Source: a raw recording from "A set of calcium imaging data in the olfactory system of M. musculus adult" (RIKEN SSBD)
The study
In vivo two-photon GCaMP imaging at several levels of the adult mouse olfactory system, comparing activity during nasal airflow (natural breathing, artificial sniffing or continuous flow) and during odors at several dilutions.

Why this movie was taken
It is one recording of many in the odor series, not chosen for what it shows, and may be uneventful. A living, tracheotomized mouse expresses GCaMP3 (brighter when calcium rises) in olfactory bulb mitral/tufted cells; that these are their dendrites in glomeruli is inferred. Odor: beta-citronellol 1:100 (dilution inferred from the file name). Artificial sniffing, one cycle per 0.6 s (inferred). Stimulus times are not recorded; onset at about 55 s is inferred from other sampled trials of the series, and offset is unknown. Both panels show the same 509 x 509 µm field (1.99 µm per pixel). Left: lightly smoothed fluorescence, fixed contrast. Right: dF/F against the 48-53 s mean, 4 µm blur: black no change, red +30%, yellow +80%, white +150% or more, blue -25%, cyan -50%. 88 frames, 0.429 s apart, 3-frame running mean, 39.9-77.3 s of an 81 s recording. No motion or bleaching correction; detector offset not subtracted. Single sniffs cannot be resolved; fast flicker or banding may be aliasing.

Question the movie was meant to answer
Does mitral/tufted fluorescence change around the inferred odor time, and if so where, in which direction and for how long?

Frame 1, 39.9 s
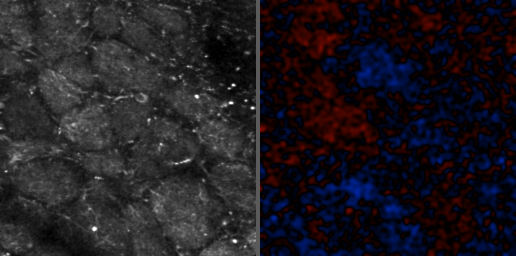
The tissue is the glomerular layer of the olfactory bulb, where sensory axons carrying the same odorant receptor converge on a glomerulus and release glutamate onto the apical tufts of its mitral and tufted cells. Depolarization and spiking let calcium into these dendrites, so GCaMP3 brightens. Juxtaglomerular interneurons, which should be unlabelled here, can inhibit both the sensory terminals and the tufts, so an odor may raise or lower the output neurons' calcium. Airflow alone can also drive the system, because many sensory neurons respond to mechanical stimulation. The experiment asks which glomeruli beta-citronellol recruits or suppresses on top of this sniff-driven activity.

About 15 s before the inferred odor onset, the mitral/tufted tufts appear to be in their ongoing, airflow-driven state. They fill closely packed, rounded glomeruli of roughly 70–130 µm with a dim, fairly even haze, crossed by brighter fine processes. Calcium is not identical everywhere: one glomerulus sits modestly below its 48–53 s level, while a neighbouring cluster sits slightly above. Because these differences roughly follow glomerular territories, they probably reflect tufts within a glomerulus fluctuating together, though aliased sniff rhythm or slow drift could contribute. No strong response is present.

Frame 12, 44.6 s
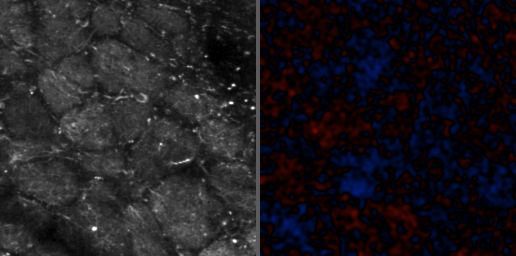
The mitral/tufted tufts stay in their ongoing, pre-odor state, with calcium wandering modestly in individual glomeruli rather than rising across the field. The large glomerulus that began below its 48–53 s level returns almost to it within about 2 s, then dips again more weakly. The slightly elevated cluster beside it fades by 43.8 s and only partly returns. Farther down, tufts that started low become mildly elevated around 43.8 s. These unsynchronized swings fit glomerulus-specific variation in airflow-driven or spontaneous input and local inhibition, shared by sister tufts, and argue against one field-wide drift; aliased sniffing could still produce some of them.

A small glomerular territory just above those tufts remains low throughout. Because the reference period comes later, this probably means its calcium has yet to rise to that level, not that it is being inhibited now. Any odor response must exceed this baseline variability.

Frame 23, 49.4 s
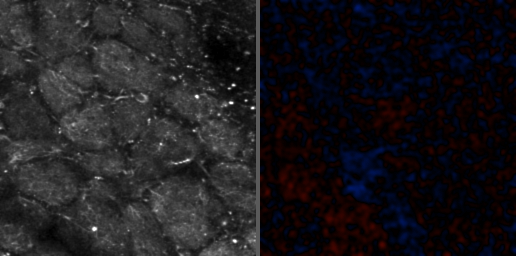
The mitral/tufted tufts are still in their airflow-driven baseline, with calcium rising and falling by small amounts in separate glomeruli. In the glomerulus near the lower corner, calcium goes from below reference at 44.6 s to above it at 46.8 s, then returns close to it. The lower tufts that were mildly elevated fall back by 46.3 s and are slightly raised again at 49.4 s. The large upper glomerulus recovers from its dip. Tufts sharing one glomerulus probably follow common sensory input and local inhibition, though aliased sniffing remains possible.

The small central territory stays mostly low, deepest around 46.8 s, almost reaching reference at 48.5 s, then dropping again. Its low calcium therefore fluctuates rather than climbing steadily. Since 49.4 s already lies inside the reference window, these tufts must rise above that mean later in the window. The quieter field from 48.5 s is partly expected for the same reason, so it does not show that activity has calmed.

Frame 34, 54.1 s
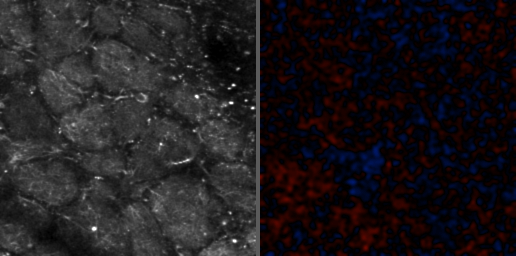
Still before the inferred odor onset, the mitral/tufted tufts in the small central territory go through a brief calcium rise. They are below reference at 50.2 s, above it by 51.1 s, highest near 51.9 s, more restricted at 52.4 s, back to reference by 53.2 s and low again at 54.1 s. This confirms the expected rise within the reference window. Because that rise lifted the mean, the territory's low values before and after are probably its usual level rather than inhibition.

The large glomerulus beside it, toward the lower left, runs roughly opposite: slightly raised, low at 51.1–51.9 s, then raised again at 54.1 s. Lateral inhibition through juxtaglomerular interneurons could produce this, but so could independent airflow-driven or spontaneous input, and aliased sniffing remains possible. A small tuft region at the upper edge also rises briefly around 51.9 s. All these swings stay below about 30%, so no odor response is evident yet.

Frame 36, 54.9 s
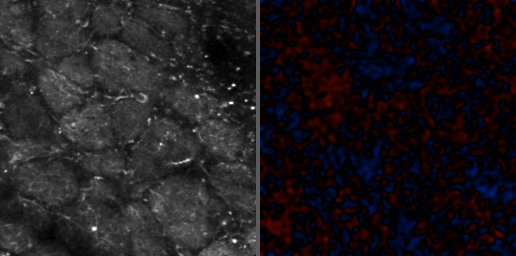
The mitral/tufted tufts reach the inferred odor onset still in their baseline state, with small calcium swings passing between glomeruli and no field-wide rise. In the large lower-left glomerulus, the mild elevation thins by 54.5 s and is back near reference by 54.9 s. The small central territory stays low through 54.5 s and only then weakens. Because the large glomerulus loses its calcium before its neighbour recovers, the opposed pattern noted earlier is not tightly locked, which slightly favours independent inputs over direct lateral inhibition.

Elsewhere, tufts in the fibre-rich upper-left glomerulus become mildly raised by 54.9 s, while the large glomerulus beside it and one near the opposite edge sit slightly low. The corner glomerulus is raised at 54.5 s and weaker afterwards. These changes match earlier baseline swings in size, so none can yet be assigned to beta-citronellol. Odor delivery, receptor transduction and GCaMP3's slow rise would also delay any visible response.

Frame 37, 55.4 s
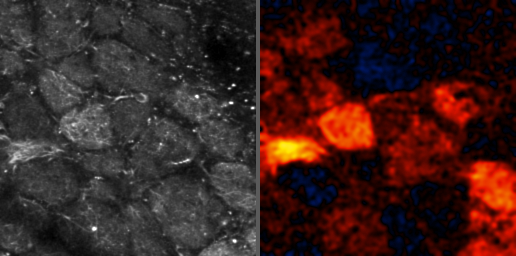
Beta-citronellol has very probably reached the nose, because the mitral/tufted tufts of several separate glomeruli raise their calcium together within one 0.43 s step, well beyond any baseline swing. The fibrous tufts at the left edge respond most, near or above +80%. The compact glomerulus beside them and one near the opposite edge reach roughly +50%, and two others on that side rise less. Since three frames are averaged, the true rise is probably steeper and its exact start is blurred.

The compact glomerulus lights up to its borders while its immediate neighbour barely changes, as expected if sister tufts share input from one receptor type. The graded strengths probably reflect differing receptor sensitivities, shaped by local inhibition. Weaker increases elsewhere could be odor or airflow-driven.

The large upper glomerulus stays slightly low, now more uniformly, and the lower-left one dips. Lateral inhibition could explain this, but both remain within their baseline range.

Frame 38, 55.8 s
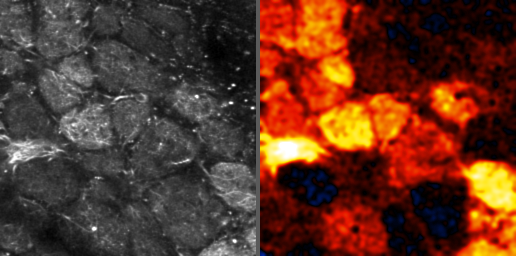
Beta-citronellol now recruits a second group of glomeruli while the first keeps climbing. Mitral/tufted calcium in the fibrous tufts passes about +150% at its core, and the compact glomerulus and the one near the opposite edge reach roughly +75% and +95%. The compact glomerulus's neighbour, almost unchanged a step ago, jumps to roughly +50% throughout its territory, so the earlier contrast between them was partly a difference in timing. A small glomerulus farther up rises even more, from no change to about +70%, and the large upper-left tufts also brighten.

The later groups probably have less sensitive receptors that need more odor to accumulate, or slower local excitation; at 1:100, broad recruitment is plausible. Frame averaging blurs the delay, which is about one sniff.

The large upper glomerulus swings from slightly low to about +9%, beyond any of its baseline swings, so it is joining weakly rather than being suppressed, although stray light from bright neighbours could add a little. The lower-left glomerulus and a large one near the lower right stay within a few percent of reference, with only scattered low spots, so inhibition cannot be read from them yet.

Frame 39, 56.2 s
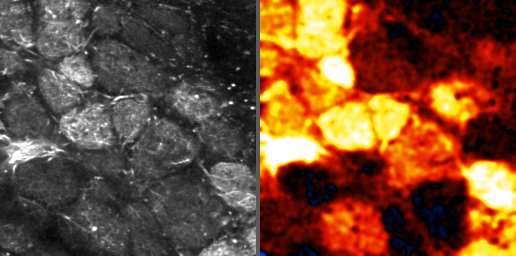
Beta-citronellol excitation is still building, and the later-recruited mitral/tufted tufts are now catching up with or passing the early ones. The compact glomerulus gains more slowly, to about +110%, while its neighbour climbs from about +50% to nearly the same level. The small glomerulus farther up also started late but reaches the +150% ceiling, so a later start does not mean a weaker response. This weakens my suggestion that later groups simply have less sensitive receptors; differences in receptor activation speed, local excitation or release from inhibition could also contribute. The 3-frame mean still smears these rises, and GCaMP3 is not linear with calcium.

A narrow process at the neighbour's lower tip brightens with its tuft, probably a dendrite carrying the same signal.

The large central glomerulus rises less and patchily, perhaps because only some dendrites are strongly driven. The large upper one is weakly excited too, at about +14%, and the lower-left one now edges above reference, to about +4%. Weak drive, or stray light from the fibrous tufts beside the lower-left one, could explain such small gains. The lower-right glomerulus alone stays flat, so lateral inhibition is not evident here.

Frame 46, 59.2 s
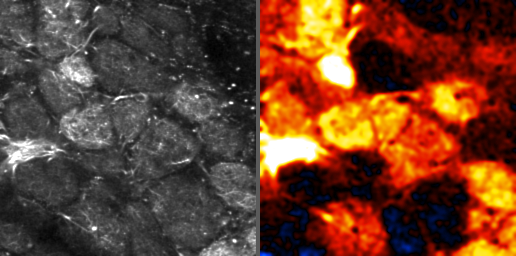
The beta-citronellol response peaks and begins to decay, at a different rate in each glomerulus. Mitral/tufted calcium in the compact glomerulus and its neighbour is highest at about 56.7–57.1 s, near +120% and +135%, then falls. The neighbour, which rose later, drops further, to roughly +60% against +75% by 59.2 s. The glomerulus near the lower opposite edge halves and the large upper-left tufts decline, while the one higher on that side falls more slowly, from about +100% to +70%. The small glomerulus and the fibrous tufts stay at the display ceiling, which would hide a partial fall.

Such unequal decay is probably sensory adaptation plus feedback inhibition, including at the axon terminals. If the odor has already ended, unequal clearance could contribute.

One glomerulus does the reverse. The elongated one at the upper edge, unchanged when the others fired, starts rising near 57 s and climbs slowly to about +20%, as if its drive accumulates over successive sniffs.

The large upper glomerulus loses its brief excitation, a peak near +17% at 56.7 s, and is back near reference. A narrow territory between the fibre-rich lower glomerulus and the lower-right one drops to about −7% by 58.0 s, slightly beyond its baseline range. Lateral inhibition or loss of airflow-driven input could cause it. The lower-right dip itself is shallow and has nearly gone by 59.2 s.

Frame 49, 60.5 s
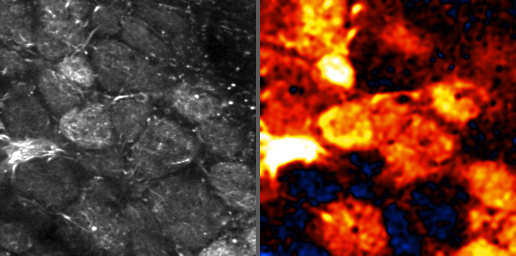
The beta-citronellol response is changing its pattern as mitral/tufted calcium decays unequally and one late glomerulus keeps rising. The compact glomerulus eases to about +60%, its rim staying brighter, while its neighbour falls to roughly +40%. The glomerulus above the fibrous tufts and the one near the lower opposite edge fade too, and the small glomerulus now drops below +150% at its rim. The fibrous tufts remain at the display ceiling. The elongated upper glomerulus instead climbs to about +30%. Slow, facilitating and rapidly adapting excitatory input to different glomeruli during one odor is known from glutamate imaging of mitral/tufted dendrites (PMC8059884), so differing sensory drive, with local feedback inhibition, is a better explanation than GCaMP3 clearance.

The narrow territory beside the fibre-rich lower glomerulus stays about 6% low. The lower-left glomerulus gives up its small gain and gathers scattered low spots, but its mean is only about at reference, so suppression there is not shown. The fibre-rich glomerulus stays excited and rises slightly, which argues against uniform drift. Lateral inhibition or reduced airflow-driven input could explain the narrow dip; the large upper glomerulus stays near reference.

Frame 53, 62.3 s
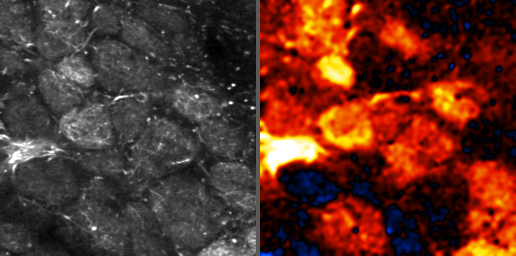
The beta-citronellol response enters a slower, uneven decline, with some mitral/tufted tufts nearly holding their level, others losing calcium and one still gaining it. The small glomerulus falls most clearly, to roughly +95%. The compact glomerulus settles near +55%, with its rim brighter than its middle, its neighbour slips to about +25%, and the lower-edge glomeruli weaken slightly. The fibrous tufts remain at the display ceiling across most of their territory. The elongated upper glomerulus reaches about +40%, so it is being driven progressively harder while most neighbours adapt. Calcium persisting about 7 s after onset, and still rising in one place, suggests continuing sensory drive, since GCaMP3 normally clears faster; adaptation and feedback inhibition may set each glomerulus's decay.

The weak decreases do not settle into a pattern. The lower-right glomerulus is slightly above reference by 62.3 s, the lower-left one sits about at reference with a few low spots, and the large upper one dips at 61.0–61.4 s and recovers, all within baseline range. Only the narrow territory beside the fibre-rich glomerulus stays low, at about −4 to −7%, so waning or renewed inhibition cannot be read elsewhere.

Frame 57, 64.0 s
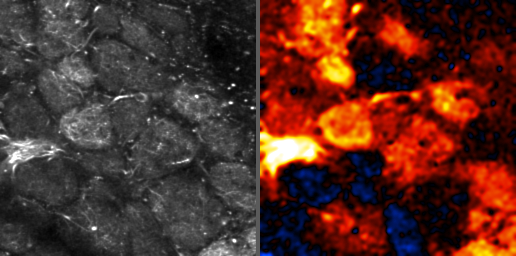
The strongest beta-citronellol responses persist while weaker ones keep fading and one narrow territory sinks further. The narrow territory beside the fibre-rich lower glomerulus deepens into a continuous low zone at about −8%, lower than any of its pre-odor values. The large upper glomerulus and the dim tufts just below the compact glomerulus gain low spots by 64.0 s, but both average only 0 to −2%, and each has been lower before the odor. The lower-left glomerulus slips to about −3%, also within its baseline range.

The fibre-rich lower glomerulus loses much of its excitation, so it no longer counts against a shared decline. But the compact glomerulus stays near +50%, the elongated upper one near +35–40%, and the fibrous tufts at or near the display ceiling, so uniform dimming is still unlikely. Lateral inhibition through juxtaglomerular interneurons could explain the narrow dip. Reduced excitatory drive could too: in other imaging, nearly all calcium decreases in mitral/tufted cells came with less glutamate reaching the same glomerulus (PMC8059884). The small glomerulus declines further, to roughly +75%, probably through adaptation or feedback inhibition.

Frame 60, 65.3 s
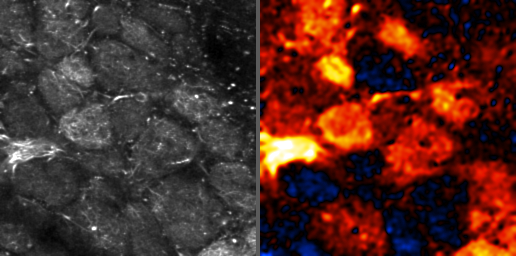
Beta-citronellol excitation continues its slow, unequal decline, while the elongated upper glomerulus gains again, to about +40%. Mitral/tufted calcium in the compact glomerulus slips to roughly +45%, and the upper-left tufts weaken slightly. The small glomerulus holds near +70%, so its earlier steep fall has paused. The fibrous tufts begin to show their decline: only the core is still at the display ceiling, and much of the territory is nearer +130%. Strong calcium about 10 s after onset is consistent with sustained sensory drive, and the elongated glomerulus's late gain shows that this drive is not simply running down everywhere.

Low calcium shifts a little between territories. The lower-right and large upper glomeruli gain low spots by 64.8–65.3 s and the dip in the lower-left one gathers in its upper part, while the dim tufts below the compact glomerulus partly recover. These changes are only 1–4%, within the pre-odor range, so airflow-driven variation, possibly aliased, explains them as well as shifting lateral inhibition. The narrow territory beside the fibre-rich lower glomerulus becomes slightly shallower but remains below reference, at about −5%.

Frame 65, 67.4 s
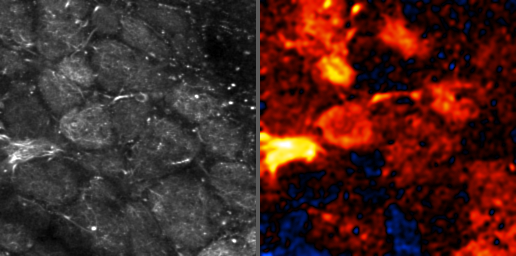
Beta-citronellol excitation now falls together across several glomeruli. Through about 66.6 s the compact glomerulus holds near +50%; by 67.4 s it drops to roughly +30%. The large central and fibre-rich lower glomeruli fade to weak, patchy elevations, and the right-side ones lose about a quarter to a third. Mitral/tufted calcium in the fibrous tufts, which had slipped to about +120–130%, drops to roughly +95%. The elongated upper glomerulus, which peaks near +50% at 66.1–66.6 s, falls to about +35% in the same step. This shared fall, after seconds of independent courses, suggests weakening sensory drive, perhaps from odor offset, although GCaMP3 lag and frame averaging leave its timing uncertain. The small glomerulus barely takes part.

The large upper and lower-right glomeruli return to or slightly above reference from about 66.1 s, and the lower-left dip thins, but these are changes of a few percent within the baseline range and need not mean that inhibition is lifting. The narrow territory beside the fibre-rich glomerulus still stays low, at about −7%, so its decrease has lasted through most of the odor response.

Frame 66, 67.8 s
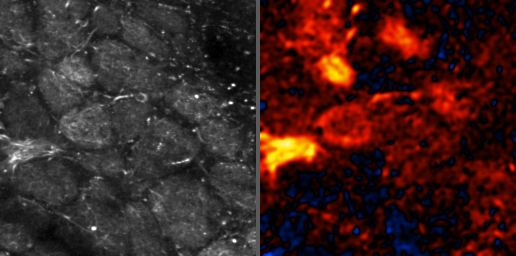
The mitral/tufted tufts keep losing beta-citronellol excitation, now in strongly driven glomeruli as well as weak ones. The compact glomerulus drops to about +20%, dimming most in its middle while its rim holds better. The large central glomerulus, the right-side glomeruli and the one near the upper right edge fade as well. The fibrous tufts fall by a quarter, from about +95% to +70%. The small glomerulus stays near +60%, and the elongated upper one slips only slightly, to just above +30%.

This extends the shared step seen at 67.4 s and fits waning sensory drive. The two holdouts have little in common before this: one responded fast and strongly, the other slowly. Sensitive receptors that stay driven as odor thins, or lasting local excitation, could keep them active, so odor offset remains unproven.

Low calcium changes little. The lower-left and lower-right glomeruli lie close to reference with scattered low spots, within baseline flicker, while the narrow territory beside the fibre-rich glomerulus stays about 5% low. Renewed inhibition cannot be inferred.

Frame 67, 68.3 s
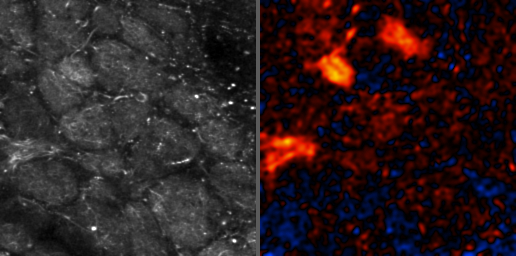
Most of the remaining beta-citronellol excitation collapses within one step, while a few glomeruli keep theirs. Mitral/tufted calcium in the compact glomerulus falls from about +20% to near reference across its territory, with scattered low spots. The right-side glomerulus and the process between them lose most of their elevation, and the upper-left tufts fade. The fibrous tufts drop from about +70% to +30%, with roughly +50% left in the brightest strands. The small glomerulus slips only to about +50%, and the elongated one near the upper edge hardly changes.

This extends the shared fall since 67.4 s and makes loss of sensory drive, perhaps odor offset, more likely. Slow clearance of a large calcium load does not explain the holdouts, because the fibrous tufts, which carried more, fall faster; lingering receptor activity or local excitation probably sustains them.

The glomerulus near the lower right edge, one of the first to respond, goes from about +10% to just below reference in this step, with low spots in its middle. Low calcium also broadens near the lower-left corner, while the large lower-right glomerulus stays slightly above reference. Loss of drive in adapted terminals or renewed inhibition could contribute.

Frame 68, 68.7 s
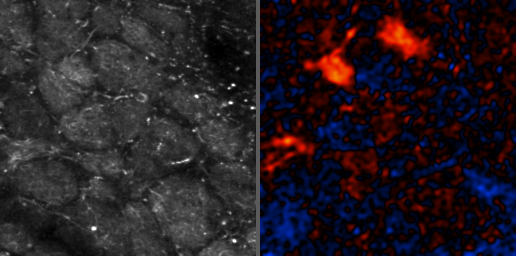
The odor excitation keeps collapsing, and mitral/tufted calcium in at least two odor-driven glomeruli now overshoots its pre-odor level. In the compact glomerulus, scattered low spots merge across much of the territory, ending sharply at its lower border, while the tufts just below stay slightly raised. The glomerulus near the lower right edge, one of the first and strongest responders, drops further, to about −6%. An undershoot confined to glomeruli that were just excited suggests something left behind by the response, such as adapted sensory terminals that respond less to airflow, or feedback inhibition outlasting excitation. Both dips are small and so far brief.

The fibrous tufts fall to about +15% on average, with the remaining calcium concentrated in strands near +25–30%. Thicker dendrites may clear calcium more slowly, or have been driven harder. The small glomerulus declines to about +35%, so it no longer resists the fall; the elongated upper one still does, at +30%, perhaps through lingering receptor activity or local excitation.

Low calcium also becomes more continuous in the lower-left corner, which was not strongly driven, so reduced airflow-driven input, lateral inhibition or slow drift is possible there.

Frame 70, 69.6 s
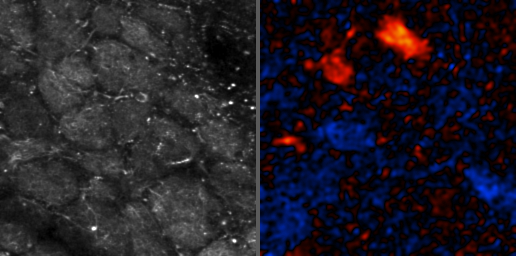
The mitral/tufted tufts of several formerly excited glomeruli sink further below their pre-odor level, as beta-citronellol excitation fades nearly everywhere else. The glomerulus near the lower right edge is deepest, at about −10%, the compact glomerulus reaches −6 to −8% with continuous low calcium across its territory, and the right-side glomerulus above is slightly low, at about −4%. The first two dips have now lasted about 1 s and are less likely to be flicker. The tufts just below the compact glomerulus also lose their slight elevation, and low calcium spreads thinly through the large lower-left glomerulus, so a broader loss of drive probably adds to the local dips. Adapted sensory terminals that respond less to airflow, or outlasting feedback inhibition, could explain the deeper part.

In the fibrous tufts, the lower strands fade by 69.1 s, leaving one short process elevated, perhaps a thick or strongly driven dendrite. The small glomerulus slips to roughly +20%, while the elongated upper one gains slightly, from about +30% to +37%. A rise after most neighbours have returned to baseline cannot be slow calcium clearance; residual receptor activity, local excitation or release from inhibition probably renews its drive.

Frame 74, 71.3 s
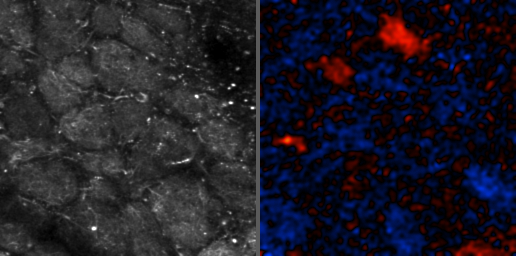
Mitral/tufted calcium now returns slowly toward baseline from both directions. In the compact glomerulus, the undershoot is deepest at about 69.6–70.0 s, then grows shallower and patchier through 71.3 s. The glomerulus near the lower right edge instead stays about 10% low throughout, so the undershoot lasts longer in one of the first and strongest responders. Recovering sensory terminals or fading feedback inhibition could set these different rates.

The elongated upper glomerulus finally declines steadily, from about +37% to +22%, and the small glomerulus slips to roughly +12%. These gradual tails contrast with the earlier collapse and suggest that residual receptor activity or local excitation is running down. In the fibrous tufts, the short process stays elevated with little change, perhaps through its own slow calcium clearance.

Other territories move separately. Low calcium spreads patchily through the large upper glomerulus, to about −5%, and the corner glomerulus rises slightly by 70.9 s, both within or near baseline swings. The narrow territory beside the fibre-rich lower glomerulus, low during the odor and briefly nearer reference at 69.1 s, sinks again to about −8 to −10%. That is beyond its baseline range, so its decrease outlasts the main excitation; inhibition or reduced airflow-driven input could maintain it.

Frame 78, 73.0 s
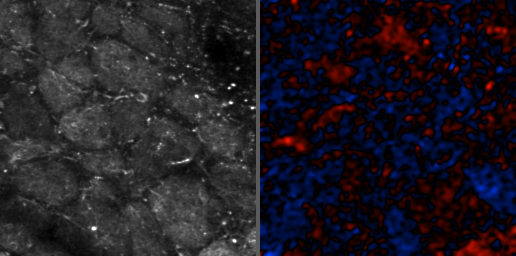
The last beta-citronellol excitation runs down without another sharp step. Mitral/tufted calcium in the elongated upper glomerulus falls from about +22% to +8%, and the small glomerulus fades more slowly to a similar level. Both stay raised about 5 s after the main collapse, so GCaMP3 clearance alone is an unlikely cause; lingering receptor activity or local excitation is probably running out. The short process in the fibrous tufts also declines.

The compact glomerulus's undershoot largely resolves by 72.1 s, while a thin crescent along its upper border becomes mildly raised. Some tufts there may recover earlier, but a slight tissue shift could produce the same edge. The glomerulus near the lower right edge recovers much more slowly and is still about 7% low, beyond its pre-odor range, so adapted input or persistent local inhibition probably lasts longer there.

The large upper glomerulus returns close to reference, and the large lower-right one becomes patchily raised, as does the corner glomerulus. These separate, small swings resemble the airflow-driven baseline. The narrow territory beside the fibre-rich lower glomerulus remains low, at about −5%.

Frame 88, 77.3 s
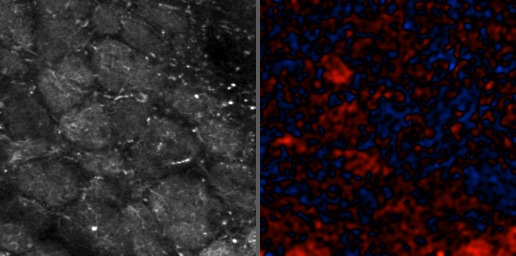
Most mitral/tufted tufts are back in an airflow-driven-like baseline about 20 s after the inferred odor onset, with small calcium swings again passing between glomeruli. The elongated upper glomerulus holds its residual elevation, near +10%, through 74.3 s, then loses most of it by 75.2 s, probably as lingering drive ends. The small glomerulus, instead of finishing its decline, rises to about +15% by 77.3 s, so not all late elevation there is a beta-citronellol tail.

In the compact glomerulus, mild elevation spreads from the upper crescent through the territory by 75.2 s and persists. This makes tissue shift a weaker explanation for that crescent and favours recovered input to its sister tufts. Its neighbour moves the other way, dipping to about −8% near 76.0 s, so the two no longer follow each other as they did during the odor. The tufts just below dip at 76.0 s, then rise by 77.3 s. The large lower-left glomerulus dips at 73.9–74.3 s and recovers, the narrow territory beside the fibre-rich glomerulus returns to reference near 74.8 s, and the lower-left corner recovers only at 77.3 s. The glomerulus near the lower right edge stays slightly low, at about −4%, nearly 10 s after losing its excitation. Fluctuating airflow input and local inhibition probably drive these changes, though aliasing or slow drift could contribute.

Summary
In each olfactory bulb glomerulus, sensory axons that share one receptor excite mitral/tufted dendrites, and local interneurons shape the output. From 39.9 to 54.9 s, glomeruli showed only small, separate calcium swings of less than about 10%, probably from airflow-driven or spontaneous activity. At 55.4 s several glomeruli rose together, and more joined by 55.8–56.2 s; the fibrous left-edge tufts and the small glomerulus reached the +150% ceiling. Most responses peaked around 56–57 s and then declined at different rates, while the fibrous tufts stayed at or near the ceiling until about 64 s. The elongated upper glomerulus instead began near 57 s and rose slowly to about +50% at 66 s. A narrow territory beside the fibre-rich lower glomerulus stayed roughly 4–8% low through most of the response. Excitation collapsed across many glomeruli at 67.4–68.7 s, probably as sensory drive weakened. The compact and right-edge glomeruli then undershot baseline, until about 72 s and to the end, while the small and elongated ones declined slowly. By 77.3 s, activity largely resembled the baseline.

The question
The movie answers clearly for increases and partly for decreases. Mitral/tufted fluorescence rises at the inferred odor time in the fibrous tufts, the compact glomerulus and right-side glomeruli (55.4 s), then in the small and upper-left ones. The main excitation lasts about 12–13 s: it is strong at 62.3 s, confined to a few glomeruli at 68.3 s and largely gone by 77.3 s. A second trial of the same odor in the same field gives nearly the same map, the same onset frame and a collapse at 67–68 s, so the link to a timed stimulus is strong. Offset near 67 s is likely, though stimulus times are unrecorded and no blank was seen. During the odor, only the narrow territory's decrease exceeds its averaged baseline range, and it recurs in the second trial. Dips in the lower-left, lower-right and large upper glomeruli stay within baseline swings. Whether the narrow decrease is inhibition or reduced excitatory input is unresolved; elsewhere, suppressed mitral/tufted calcium usually accompanied reduced glutamate (PMC8059884).

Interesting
1. Glomeruli differed in time course as well as strength. The small glomerulus started late but peaked high, and the elongated one ramped for 9 s, regained a little at 69.6 s and outlasted the collapse. The slow ramp and outlasting also occur in the second trial. Slow, facilitating glutamate input is known elsewhere (PMC8059884), so receptor or input kinetics are plausible. I am confident of the pattern, not the cause. Imaging sensory terminals and mitral/tufted tufts together, with recorded valve times and several dilutions, would separate them.

2. Strongly excited glomeruli fell below baseline after losing their excitation: the right-edge one to about −10%, still low at 77.3 s, and the compact one to about −7% at 68.7–72.1 s. Adapted terminals or outlasting feedback inhibition could cause it. My confidence in the undershoot is moderate: it is small and neighbours also dipped, but both dips recur, somewhat shallower, in the second trial. Odor-free airflow and local GABA-receptor block would test the cause.

3. A process beside a ring-shaped profile, probably a cell body with a dark nucleus, held a steady elevation from about 56 to 66 s while its neighbours' responses decayed, and was near baseline at 68.3 s. The ring itself rose only weakly. It may be one tufted cell's dendrite carrying odor-driven activity that adapts little. Its brightening is fairly certain, its identity is not. A z-stack with sparse labelling or dye filling could trace which glomerulus drives it.

